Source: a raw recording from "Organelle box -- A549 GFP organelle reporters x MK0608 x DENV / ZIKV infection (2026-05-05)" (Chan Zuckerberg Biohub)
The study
Live A549 human lung adenocarcinoma cells carrying one GFP organelle marker and one mCherry virus reporter are imaged with or without dengue or Zika virus, and with the replication inhibitor MK-0608 or its solvent DMSO.

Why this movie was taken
It is one of 16 fields of well F4 (Zika virus plus DMSO vehicle), part of a systematic collection; nobody chose it for what it shows. Companion wells with this marker are uninfected with DMSO (F2) or 30 µM MK-0608 (F3). Top left: GFP-TOMM20, mitochondrial outer membrane. Top right: label-free phase, one plane. Bottom left: mCherry pAL17, a Zika translocation sensor; from general knowledge, not the record, such sensors are anchored in the endoplasmic reticulum and are designed to enter the nucleus if cut by the viral protease. Bottom right: merge, GFP green, mCherry magenta. Four frames, at 0, 6, 12 and 18 h after the first; filming began a few hours after virus was added, dose not given. 0.353 µm per pixel. Spinning-disk confocal; GFP is a maximum projection that may not span the whole cell depth. Gamma 0.7, fixed contrast, bright parts can saturate; no bleaching, drift or focus correction. Cells can move, divide or detach unseen between frames.

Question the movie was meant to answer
Do the sensor's location, the mitochondria or the cells' shape and number change over 18 h in the Zika-infected well, and in which cells?

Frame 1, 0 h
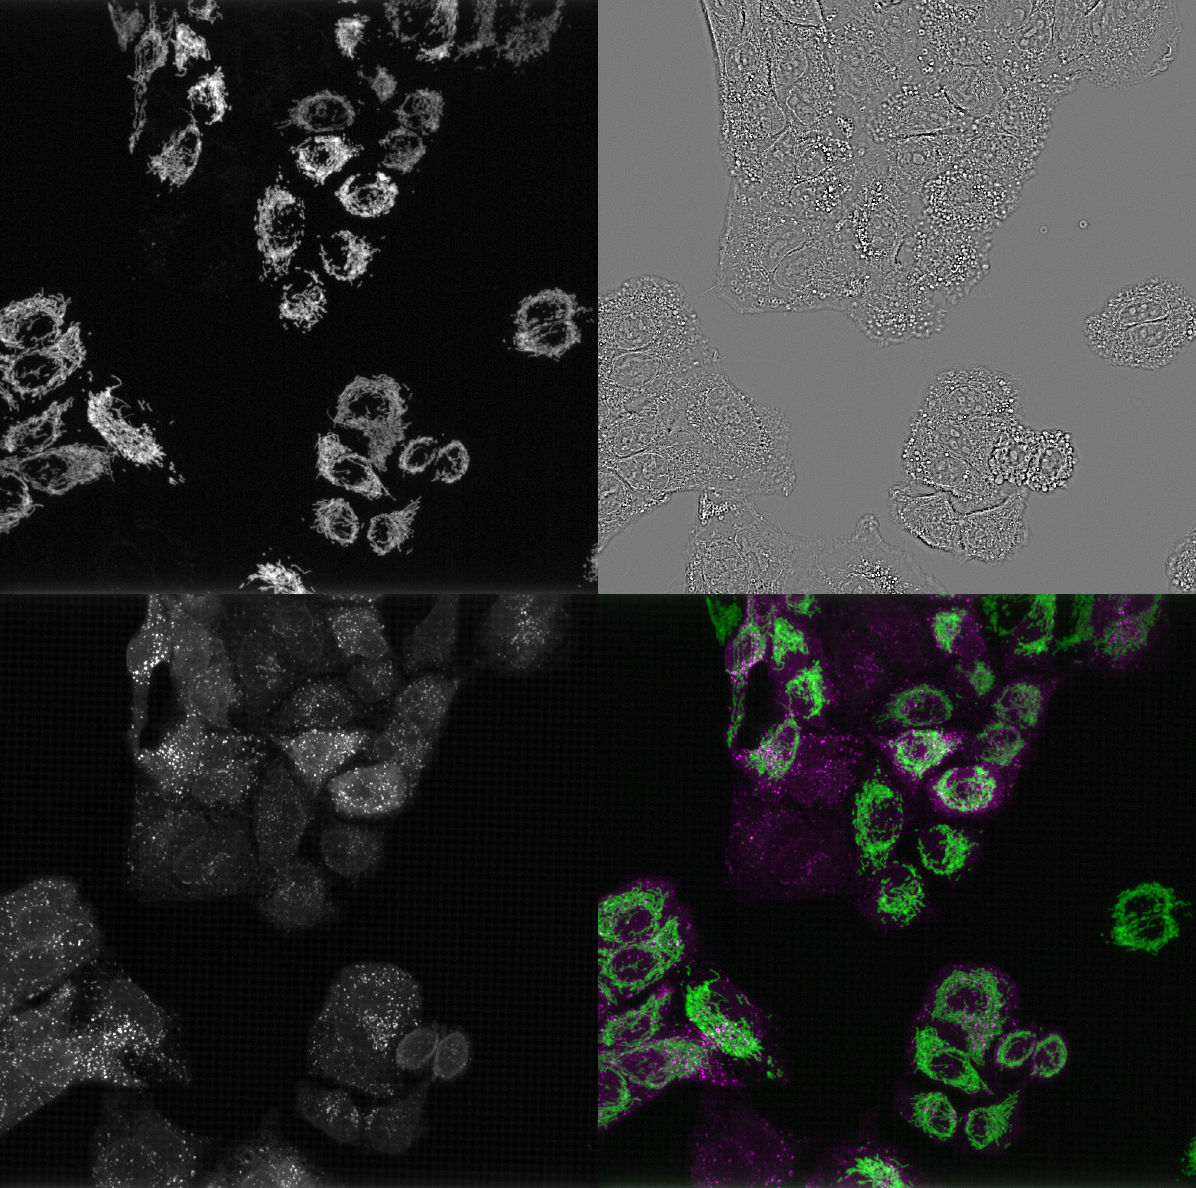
These A549 cells, a human lung epithelial line, grow as flat islands held together by cell contacts. Zika virus enters such cells, and its RNA is translated and copied at the endoplasmic reticulum, where the viral NS2B-NS3 protease cuts the polyprotein. The sensor exploits that step: tethered to the ER while intact, it should release mCherry into the nucleus once cleaved. Nuclear mCherry would therefore report protease activity, while TOMM20 shows whether the mitochondrial network holds its shape. With only DMSO present, nothing is blocking viral replication.

A few hours after virus addition, the cells look healthy and show no clear sign of protease activity. They are spread and attached, and their mitochondria form long, thread-like networks around the nuclei in most cells. The sensor lies as a cytoplasmic haze with bright puncta, possibly mCherry held in lysosomes or aggregates; uninfected wells show the same haze and puncta, so neither marks infection. Two small, rounded, touching cells beside the lower cluster are probably recent daughters. Their nuclei are outlined by sensor, brighter at the rim than inside, as expected for intact protein in the nuclear envelope, which is continuous with the ER.

Expression is uneven: some spread cells carry sensor but almost no GFP-TOMM20, and the isolated pair at the far side has mitochondria but almost no visible sensor, so it cannot report infection. Absence of nuclear signal does not mean a cell is uninfected.

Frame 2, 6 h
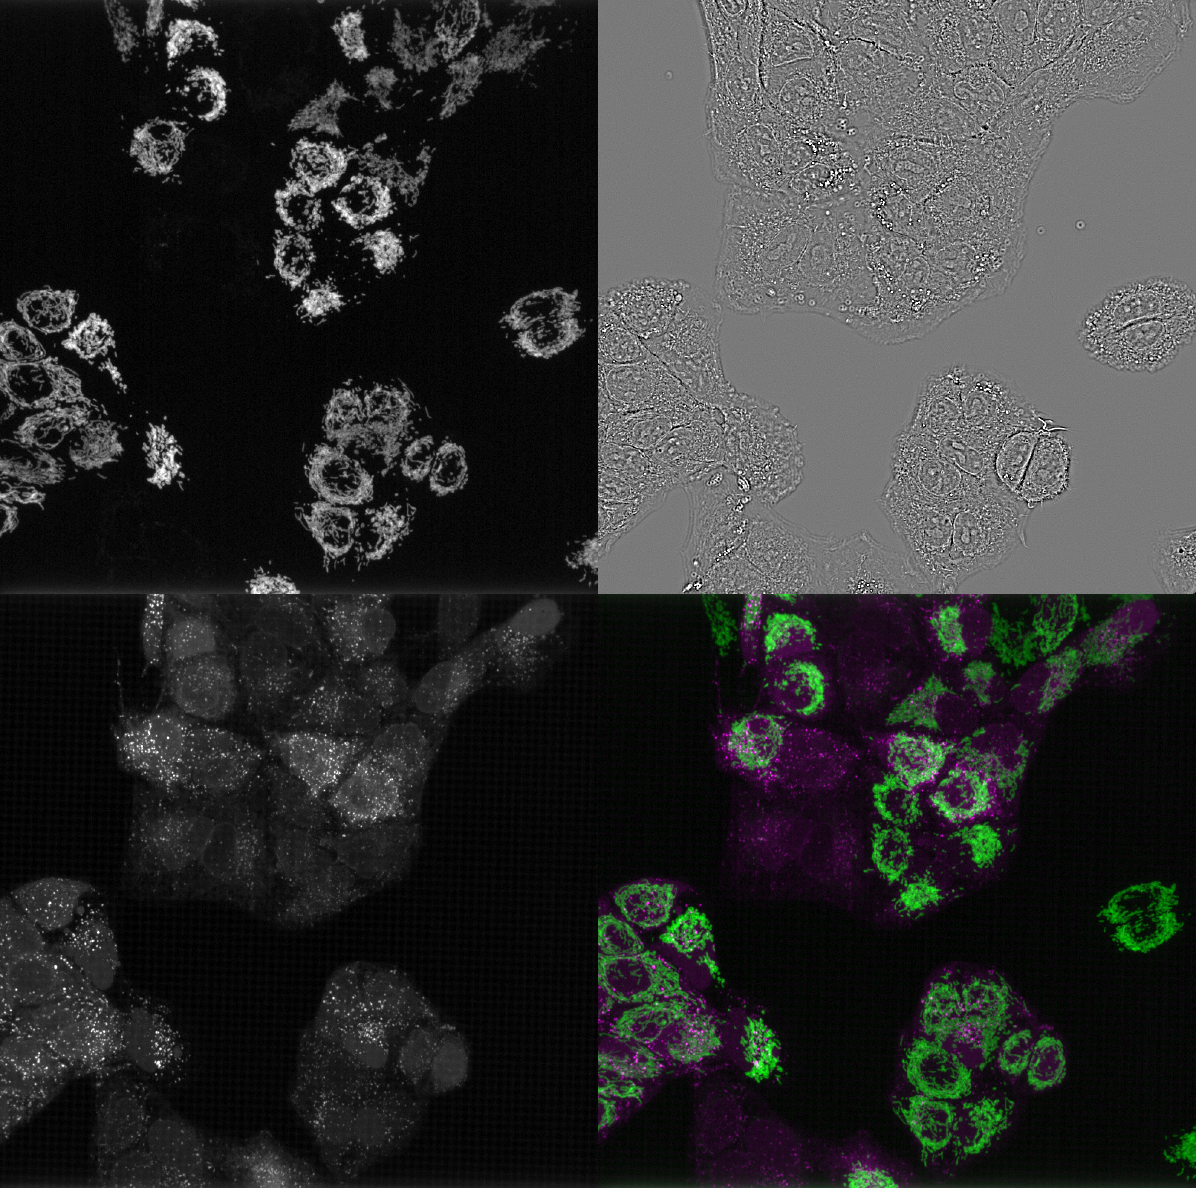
Some cells may now be starting to cleave the sensor, but the sign is too weak to be decisive. Smooth mCherry ovals of nuclear size and position stand slightly above the cytoplasm in several cells of all three sensor-expressing groups. In the lower cluster the two clearest reach only about twice their surroundings, and one of them belongs to the small pair, where the bright nuclear rim seen at 0 h has given way to an evenly filled nucleus. That fits early NS2B-NS3 activity. Uninfected wells at the same hour also show faint nuclear ovals, so cell thickness, focus or a little leaked sensor could still explain most of them. Puncta persist in most cells.

The cells are healthy enough to divide. Two mitochondrial rings replace one large ring in the upper part of the lower cluster, and two TOMM20-bright cells now stand where one elongated cell lay at the edge of the left-hand island; a tall cell near the tip of the upper island has probably divided as well. The small pair stays compact and domed, with a sharp border between the two cells. No loss or collapse of cells is evident.

Mitochondria stay filamentous in many cells, but look shorter and more broken at the tip of the upper island, where rods were already common. Uninfected fields shorten slightly over the same hours, so this cannot be credited to infection.

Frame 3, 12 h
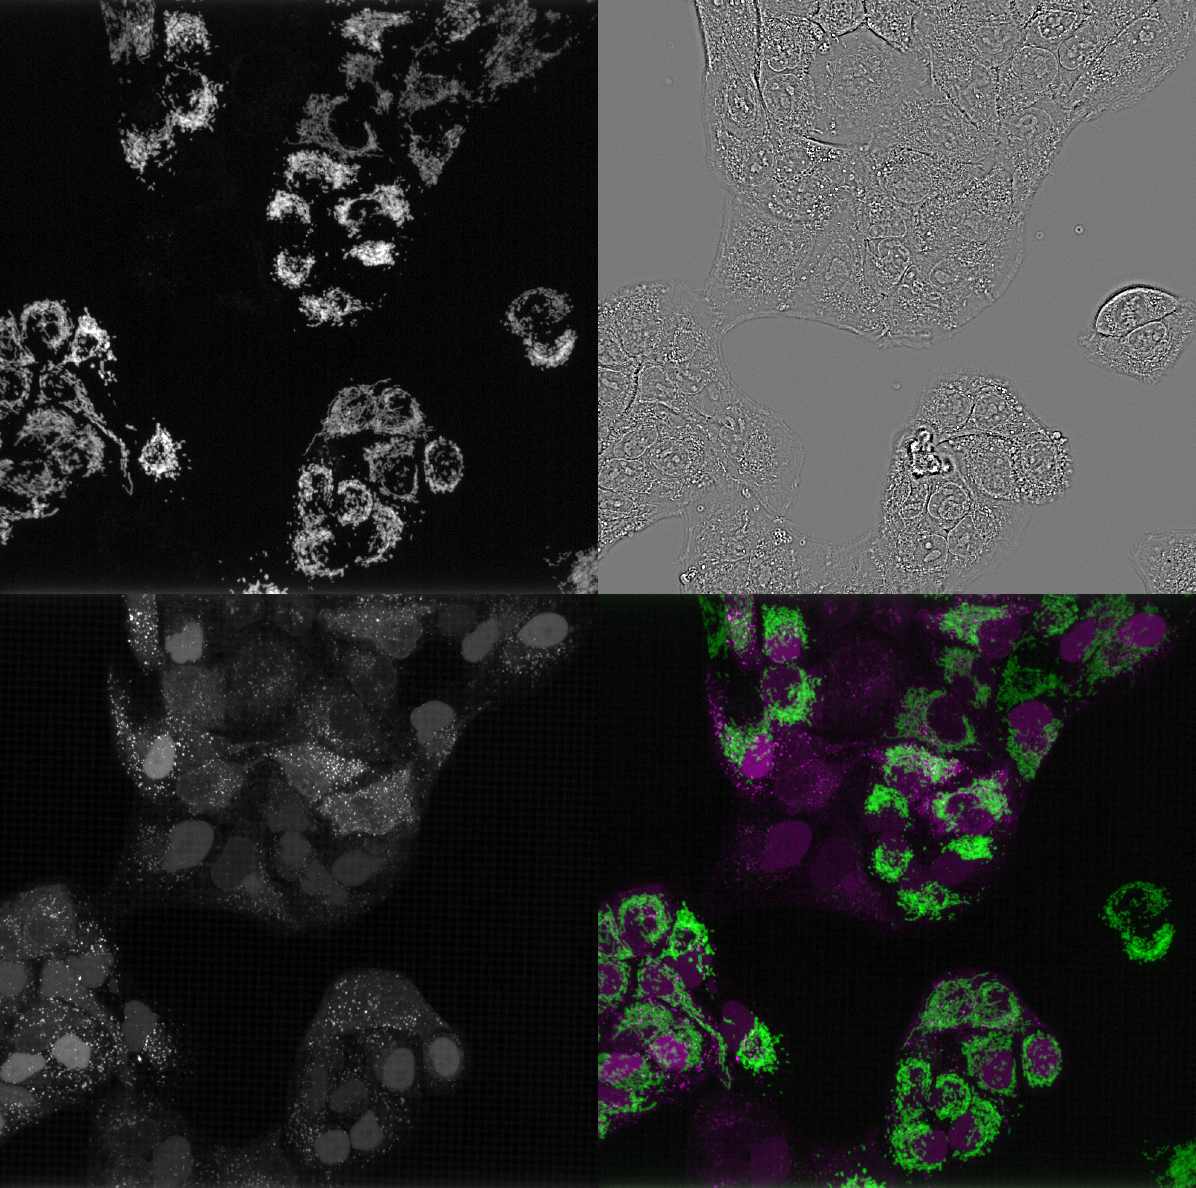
Many cells now hold the sensor in their nuclei, so NS2B-NS3 cleavage is probably under way. About ten nuclei are at least twice as bright as the cytoplasm around them, in scattered cells along both sides of the upper island, in the left-hand island and in the lower cluster. No smooth nucleus reaches that level in three uninfected fields at the same hour, so leaky sensor is an unlikely explanation. A comparable ER-tethered dengue sensor begins entering nuclei about 8 h after infection (PMC9640912), which fits this timing. Around the strongest lower-cluster nuclei the cytoplasmic haze has dimmed, as expected if tethered sensor is being released. Neighbours differ: the two upper cells of the lower cluster keep puncta and no distinct nuclear signal, as do the brightest sensor cells in the upper island, suggesting infection at different stages.

Mitochondria are short rods and dots in the upper island's tip and the lower half of the lower cluster, while the upper lower-cluster pair keeps long threads. Some left-island cells with nuclear mCherry still hold threads too, so fragmentation does not track cleavage cell by cell.

Division continues. One cell of the isolated sensor-poor pair has rounded up, lost its nuclear outline and gathered dense material in a central band, so it is probably in mitosis, which itself can fragment mitochondria. Two smaller mitochondrial rings replace one large ring in the lower cluster, probably another division; a refractile clump nearby, with faint diffuse TOMM20, is probably a dying cell.

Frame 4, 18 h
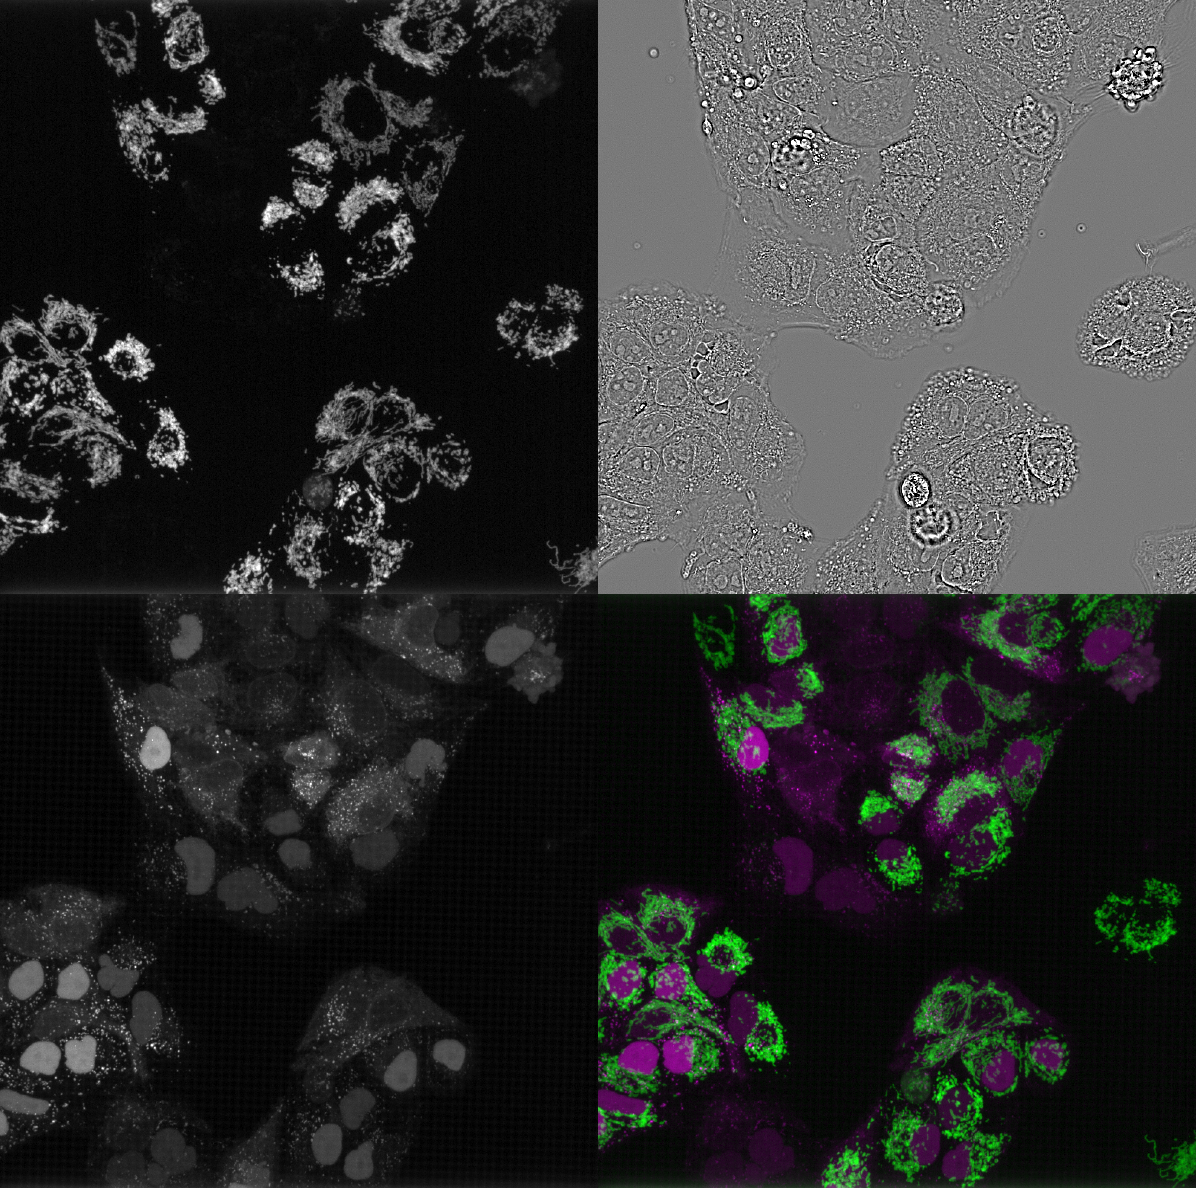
Sensor cleavage has probably spread further, and more cells are rounding or dying. About 18 nuclei are now at least twice as bright as their cytoplasm, against about ten at 12 h and one in three uninfected fields together. In the left-hand island, two nuclei that were faint at 12 h have roughly doubled and joined the two already bright ones, with an elongated positive nucleus at the edge; continued NS2B-NS3 activity with nuclear accumulation would explain this. Several positive nuclei are notched or lobed. In other Zika-infected A549 cells, replication membranes gather on one side of the nucleus (PMC13288479); that they dent it here is a guess. The upper lower-cluster pair still lacks distinct nuclear signal.

That pair keeps long mitochondrial threads, as do two negative left-island cells, whereas many nuclear-positive cells have scattered rods and dots. The association is stronger but incomplete, since other bright-nucleus cells keep longer mitochondria.

About six refractile, vacuolated or granular rounded bodies are now present, against one clump at 12 h. They include a blebbed cell hanging from the upper island's edge and a round body in the lower cluster, both with diffuse TOMM20 and probably dying; others lie within the upper island and at its tip. Uninfected fields show occasional rounded cells, so the virus is a likely but unproven cause. Division probably continues: two small punctate-sensor cells replace one mitochondrial crescent, while the isolated group, which held the mitotic cell, now shows three mitochondrial masses.

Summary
Zika virus makes its proteins at the ER, where its NS2B-NS3 protease should cut the ER-anchored sensor and send mCherry into the nucleus. At 0 h the A549 cells are spread in islands, with mostly filamentous mitochondria, sensor haze and puncta in the cytoplasm, and no nucleus filled above its rim. By 6 h faint nuclear signal appears in several cells, too modest to separate from uninfected wells. By 12 h about ten nuclei are at least twice as bright as their cytoplasm, and by 18 h about 18; cleavage probably starts at different times in different cells. Three uninfected fields show one such nucleus in all at 18 h, while a second field of this well repeats the rise. Many nuclear-positive cells have mitochondria reduced to rods and dots, although some keep threads. Divisions continue, including a probable mitosis at 12 h, but about six rounded, vacuolated or blebbed bodies are present by 18 h, some probably dying. These changes fit advancing infection.

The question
Sensor location changes clearly: nuclear signal is tentative at 6 h, distinct at 12 h and stronger at 18 h, in parts of all three sensor-expressing groups but not in the upper pair of the lower cluster. The uninfected wells make leak, focus or time in culture unlikely causes. The mitochondrial answer is weaker: positive cells tend to have shorter mitochondria than negative neighbours at 18 h, but the field-wide shortening is not clearly greater than in uninfected wells. Zika fragments mitochondria in retinal epithelial cells but has been reported to fuse them in Huh-7 cells (both in PMC7381349), so neither direction is diagnostic. Most cells keep their spread shape; rounding or blebbing rises from one clump at 12 h to about six bodies at 18 h. Net cell number is unresolved, because probable divisions, deaths and movement across the field edge overlap between 6 h frames. F2 and F3 are both uninfected, so showing that replication is required needs an infected, MK-0608-treated well.

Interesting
1. Probable sisters share their fate. The upper pair of the lower cluster, which arose by 6 h, stays without distinct nuclear signal in both cells, while the two TOMM20-bright cells that replace one cell at the left-hand island's edge both become positive, to similar levels. Infection state may be inherited at division, or neighbours may share exposure. Confidence is low, with two pairs and 6 h gaps; frequent imaging with lineage tracing and viral RNA staining would test it.

2. Cytoplasmic sensor falls as nuclei fill. Around the strongest lower-cluster nuclei the haze dims from 6 to 18 h and some cells lose puncta, whereas the negative pair keeps puncta. Cleavage may empty the ER pool and divert sensor from lysosomes or aggregates. Confidence is moderate for the haze and low for puncta, since left-island cells retain them; lysosome staining and a non-cleavable sensor would help.

3. Several positive nuclei are notched or lobed at 18 h, also in a second field of the same well. Replication membranes gathering on one side of the nucleus, as in other infected A549 cells (PMC13288479), could press on it. Mitochondria crowding one side of the nucleus is not evidence for this, because uninfected cells show it too. The shapes are fairly clear, the cause is speculative; stain lamin, dsRNA and NS3, and compare infected cells with and without MK-0608.

